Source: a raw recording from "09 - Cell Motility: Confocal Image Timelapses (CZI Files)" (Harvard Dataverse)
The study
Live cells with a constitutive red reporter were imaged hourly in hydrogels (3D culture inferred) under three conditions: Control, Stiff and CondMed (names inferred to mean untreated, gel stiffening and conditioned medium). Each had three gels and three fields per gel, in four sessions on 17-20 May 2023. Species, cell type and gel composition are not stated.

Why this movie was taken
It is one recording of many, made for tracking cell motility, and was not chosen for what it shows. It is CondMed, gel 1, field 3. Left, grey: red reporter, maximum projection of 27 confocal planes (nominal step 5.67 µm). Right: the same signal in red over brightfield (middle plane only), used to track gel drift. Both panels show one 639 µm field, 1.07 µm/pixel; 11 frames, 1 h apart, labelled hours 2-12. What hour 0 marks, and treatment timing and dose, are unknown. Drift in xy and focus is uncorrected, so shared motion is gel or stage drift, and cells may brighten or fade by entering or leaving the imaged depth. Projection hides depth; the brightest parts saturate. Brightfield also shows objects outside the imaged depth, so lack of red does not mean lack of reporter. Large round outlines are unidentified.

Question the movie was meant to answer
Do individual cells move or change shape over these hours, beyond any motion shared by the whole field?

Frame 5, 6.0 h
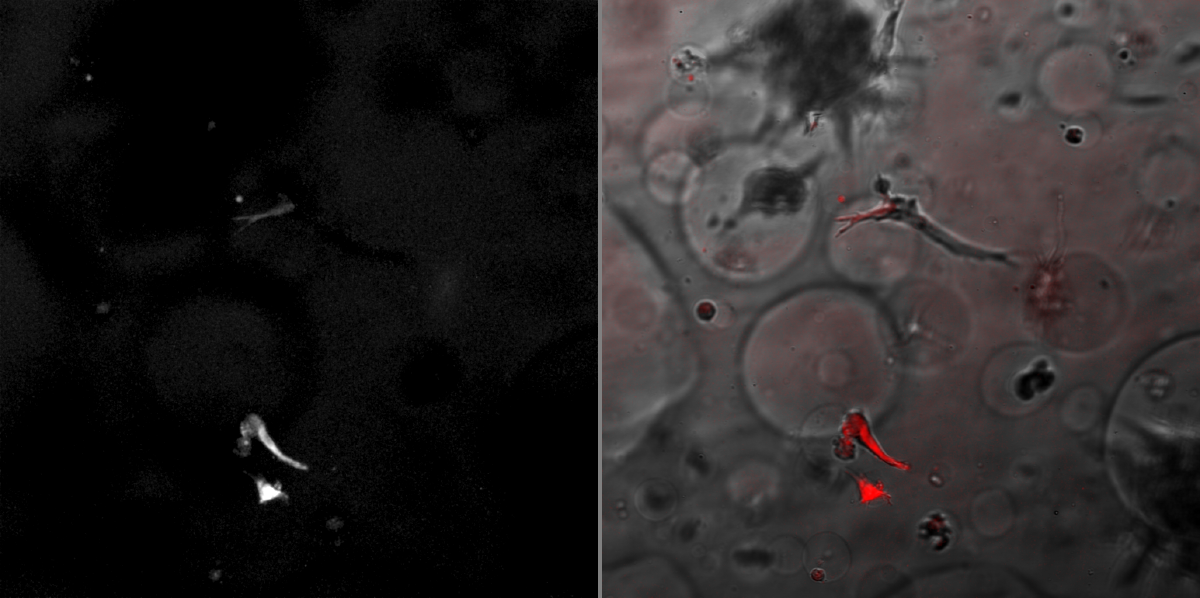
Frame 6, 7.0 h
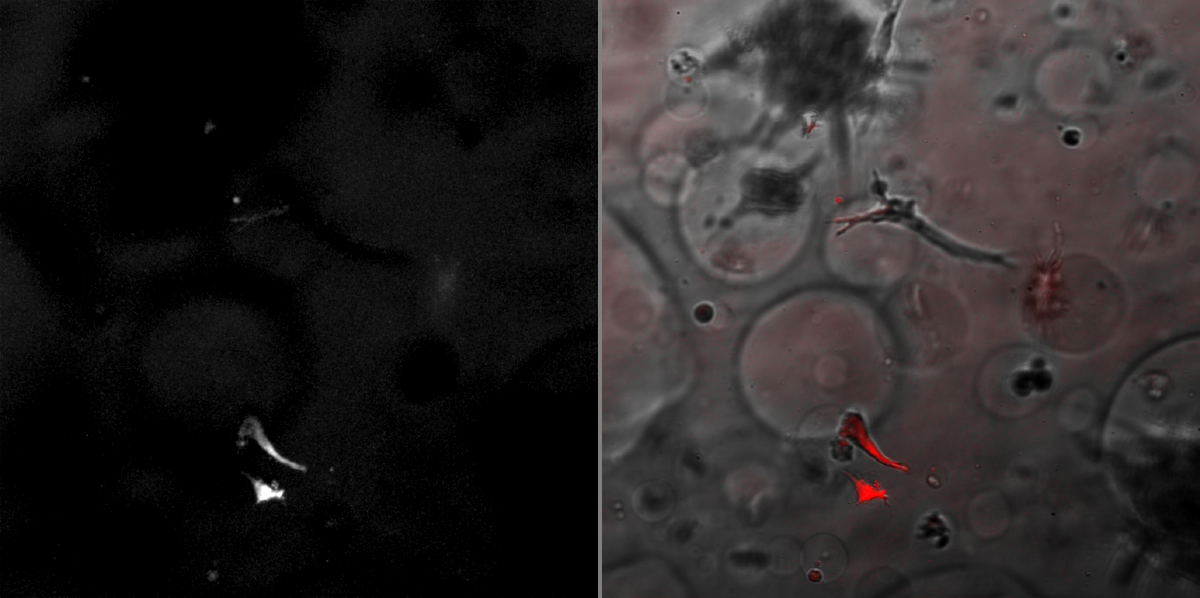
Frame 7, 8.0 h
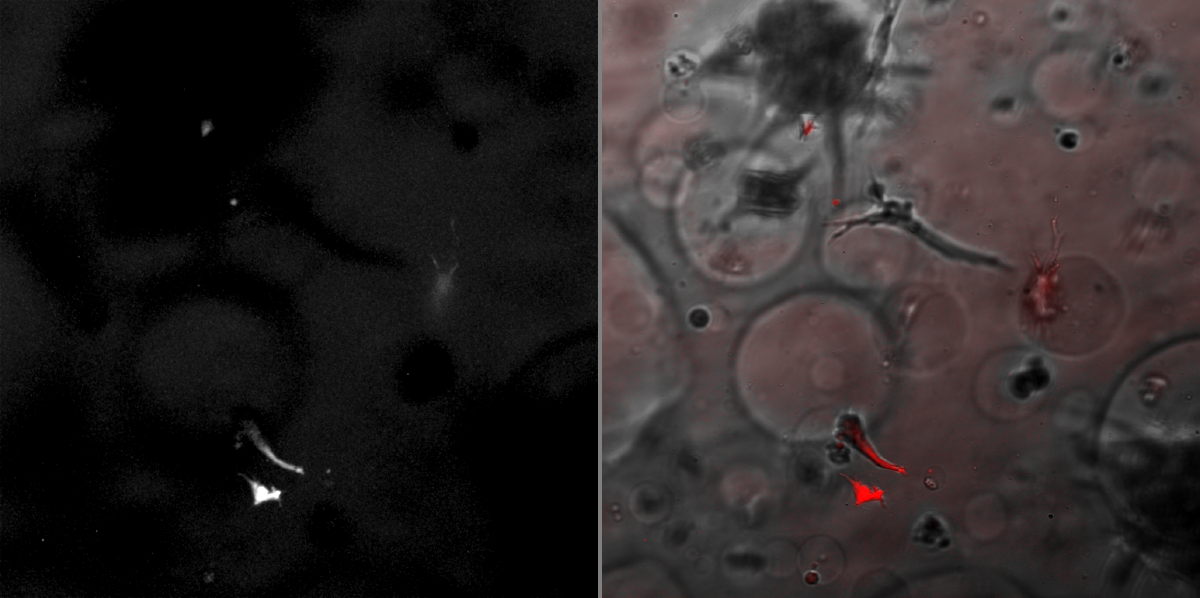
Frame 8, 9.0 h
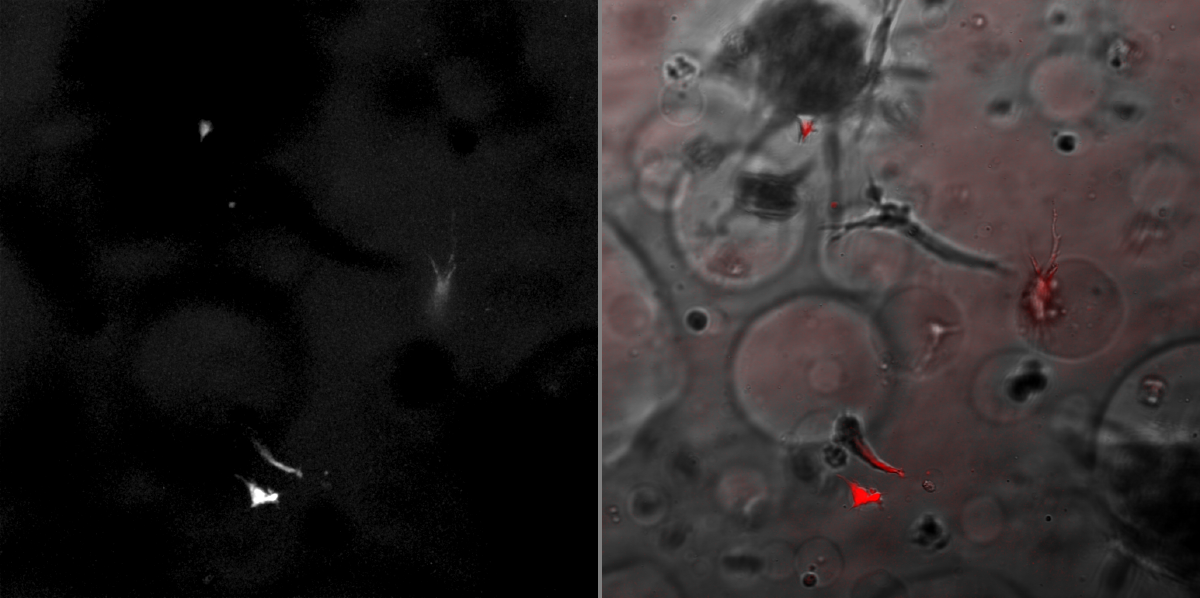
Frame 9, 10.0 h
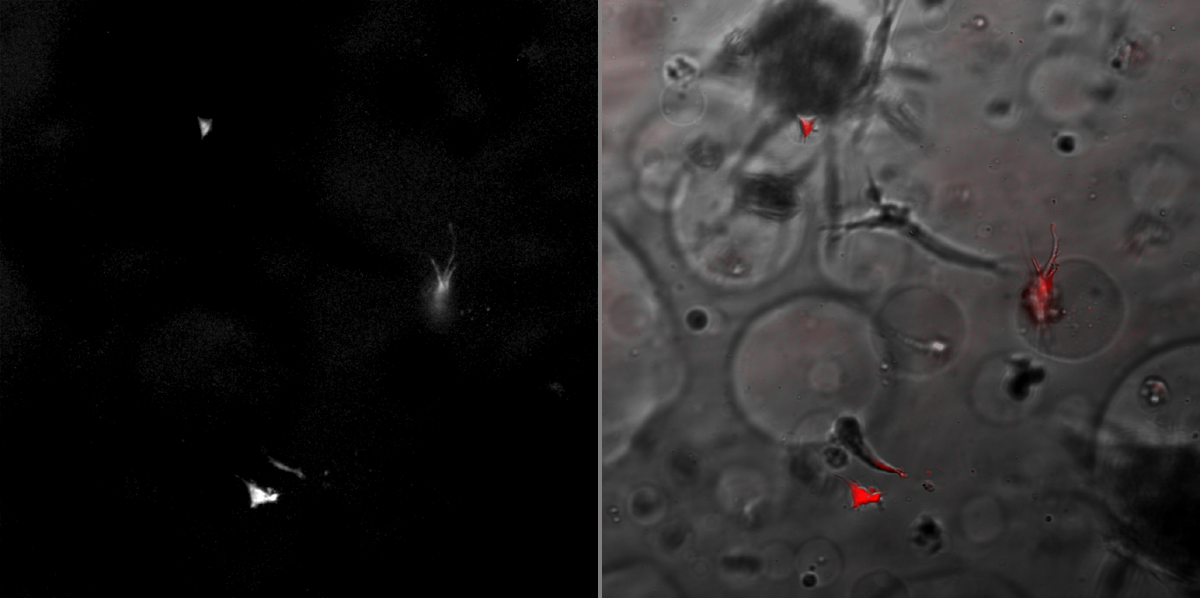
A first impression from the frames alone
A thick process advances from the aggregate past a stationary polarized cell. Seen: the process is nearly static until 6 h, then lengthens by about 100 µm by 11 h, with its darkest stretch also moving outward, while the aggregate and the neighbouring fork stay in place. The late onset and movement of the dark stretch fit collective outgrowth or cells leaving along a track. It is defocused throughout and the imaged depth is changing, so a tilted pre-existing strand could mimic growth.

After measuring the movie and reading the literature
A dark strand lengthens from a cell clump
In one movie a dark strand about one cell wide appears to push roughly 100 micrometres out of a cell clump in about five hours, most likely a cell crawling or stretching outwards, although drifting focus could have exaggerated or, less likely, mimicked the growth.

This concerns one strand on one aggregate. The decisive test, registering brightfield in depth, cannot be run, because only the middle plane was kept; nor can nuclei be followed. Growth is therefore inferred, not shown.

Seen: a dark process points from a large aggregate towards a forked red cell. After drift correction its sharp tip stays near y=142-151 px from 2 to 6 h, then reaches about 240 px by 10 h and stops near 245 px. That is roughly 100 µm in five hours. Its darkest stretch also moves outwards, by about 55 px, though the base darkens again at the end. The same darkening measure in six other corridors ends at 0.04-0.37, against 0.78 for the strand. The reader's 'in place' is right for the fork (1 px) but not for the aggregate (8 px) or the strand's base (23 px).

Focus drifts over the same hours: the fork loses half its sharpness while two other cells gain it. Could that unveil an old strand? At 2 h the dip ahead of the tip is about 2 grey levels, against 23-44 later, and more than 12 px of blur would be needed to hide it, whereas the fork changed by only 3-4 px. That favours growth. Against it, a faint broad shadow runs ahead of the tip from 3 h and strengthens gradually, contrast changes near the base too, and other processes on the aggregate come into view during the movie. Blur of transparent objects is not Gaussian, so the test is only a bound. I put real outward movement at about 70% and focus unveiling at about 22%.

Untested: whether this is one cell or several, whether it follows a track, and whether the fork guides it. The width, 11-17 µm with blur, suits one elongated cell without excluding more. 'Collective outgrowth' is therefore unsupported.

In 0 of 5 other movies opened did a process advance from an aggregate. One (CondMed gel 3 field 2) shows a measured related event, an elongated cell moving about 90 µm past a fixed bead; another (CondMed gel 1 field 1) suggests one by eye, but its measured edge did not advance. The other three were only viewed. Nothing can be said about conditions.

The record reports no such event and no paper was found. The nearest opened paper, PMC13639091, describes single cells and strands leaving fibroblast spheroids over hours; PMC3857815 describes single fibroblasts elongating and then moving their bodies in synthetic gel. Nothing general is left as new. Registered brightfield stacks with a nuclear label would settle it.

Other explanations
1. Pre-existing tilted strand unveiled by focus drift (about 22%). For: steady focus drift, the faint leading shadow from 3 h, the contrast change along the base, and other processes on the same aggregate also becoming visible: right one lengthens gradually at 2-10 h, lower-right one appears at 9-10 h, both of which could be focus. Against: near-empty corridor at 2 h, the blur bound, the sideways swing. Differing timings of the other processes do not discriminate, since they may lie at different depths.
2. Aggregate or gel rotation bringing a steep strand into plane (about 8%). For: 8 px aggregate shift and 23 px base shift. Against: a large rotation would be needed, while the aggregate's texture stays correlated between frames (0.76-0.91).
3. Multicellular strand or cells following a track: not separable from a single cell. The proximal re-darkening by 12 h fits a follower; no nuclei or boundaries are resolved. Width 10-16 px FWHM (11-17 µm, blur included) fits one cell but does not exclude several.
4. Guidance by the fork cell: untested. The strand pointed this way at 2 h and passes the fork; relative depth and contact are unknown.
5. Splicing or repeated frames: none seen. The maximum projection and its saturation affect only the red channel; the strand is seen in single-plane brightfield.

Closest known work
All opened papers were read as passages around search terms, not in full.
Nearest: PMC13639091 (opened). Fibroblast spheroids in collagen send out detached single cells and collective streams; strands over 50 µm counted; suppressed by a protease inhibitor. Same: strands leaving an aggregate over hours. Differs: known cells, collagen, many spheroids. Left as new: nothing beyond one unreplicated time course.
PMC7229653 (opened): cells invade collagen from fibroblast spheroids within a few hours, singly or collectively. Same event, different matrix and cells.
PMC3857815 (opened): single dermal fibroblasts in degradable PEG gel elongate, attach, translocate the cell body and release the rear. Same sequence as the apparent one here; not from an aggregate.
PMC9980292 (opened): lung fibroblasts in hydrogel, conditioned medium; no matching event in passages read.
PMC8375131 (abstract only): fibroblast-led invasion with tracks from coculture spheroids.

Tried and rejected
Contiguous-length measure: implausible for the main strand at 11-12 h (0 px) and erratic for the left process. Dark cell's process as a static control: unstable. Red in the strand corridor: dominated by bead and fork tips. Tip step against xy drift step (r=-0.13, n=10): xy drift does not measure focus, so no weight. Integrated darkness as a conserved quantity: not conserved even near the base, so it cannot decide. Gaussian fits ahead of the tip at 3-6 h hit the search and width limits; replaced by a check. An earlier statement that the ground ahead was flat to half a grey level was a fit residual at 2 h only and is withdrawn. A patch-drift attempt failed and was redone.

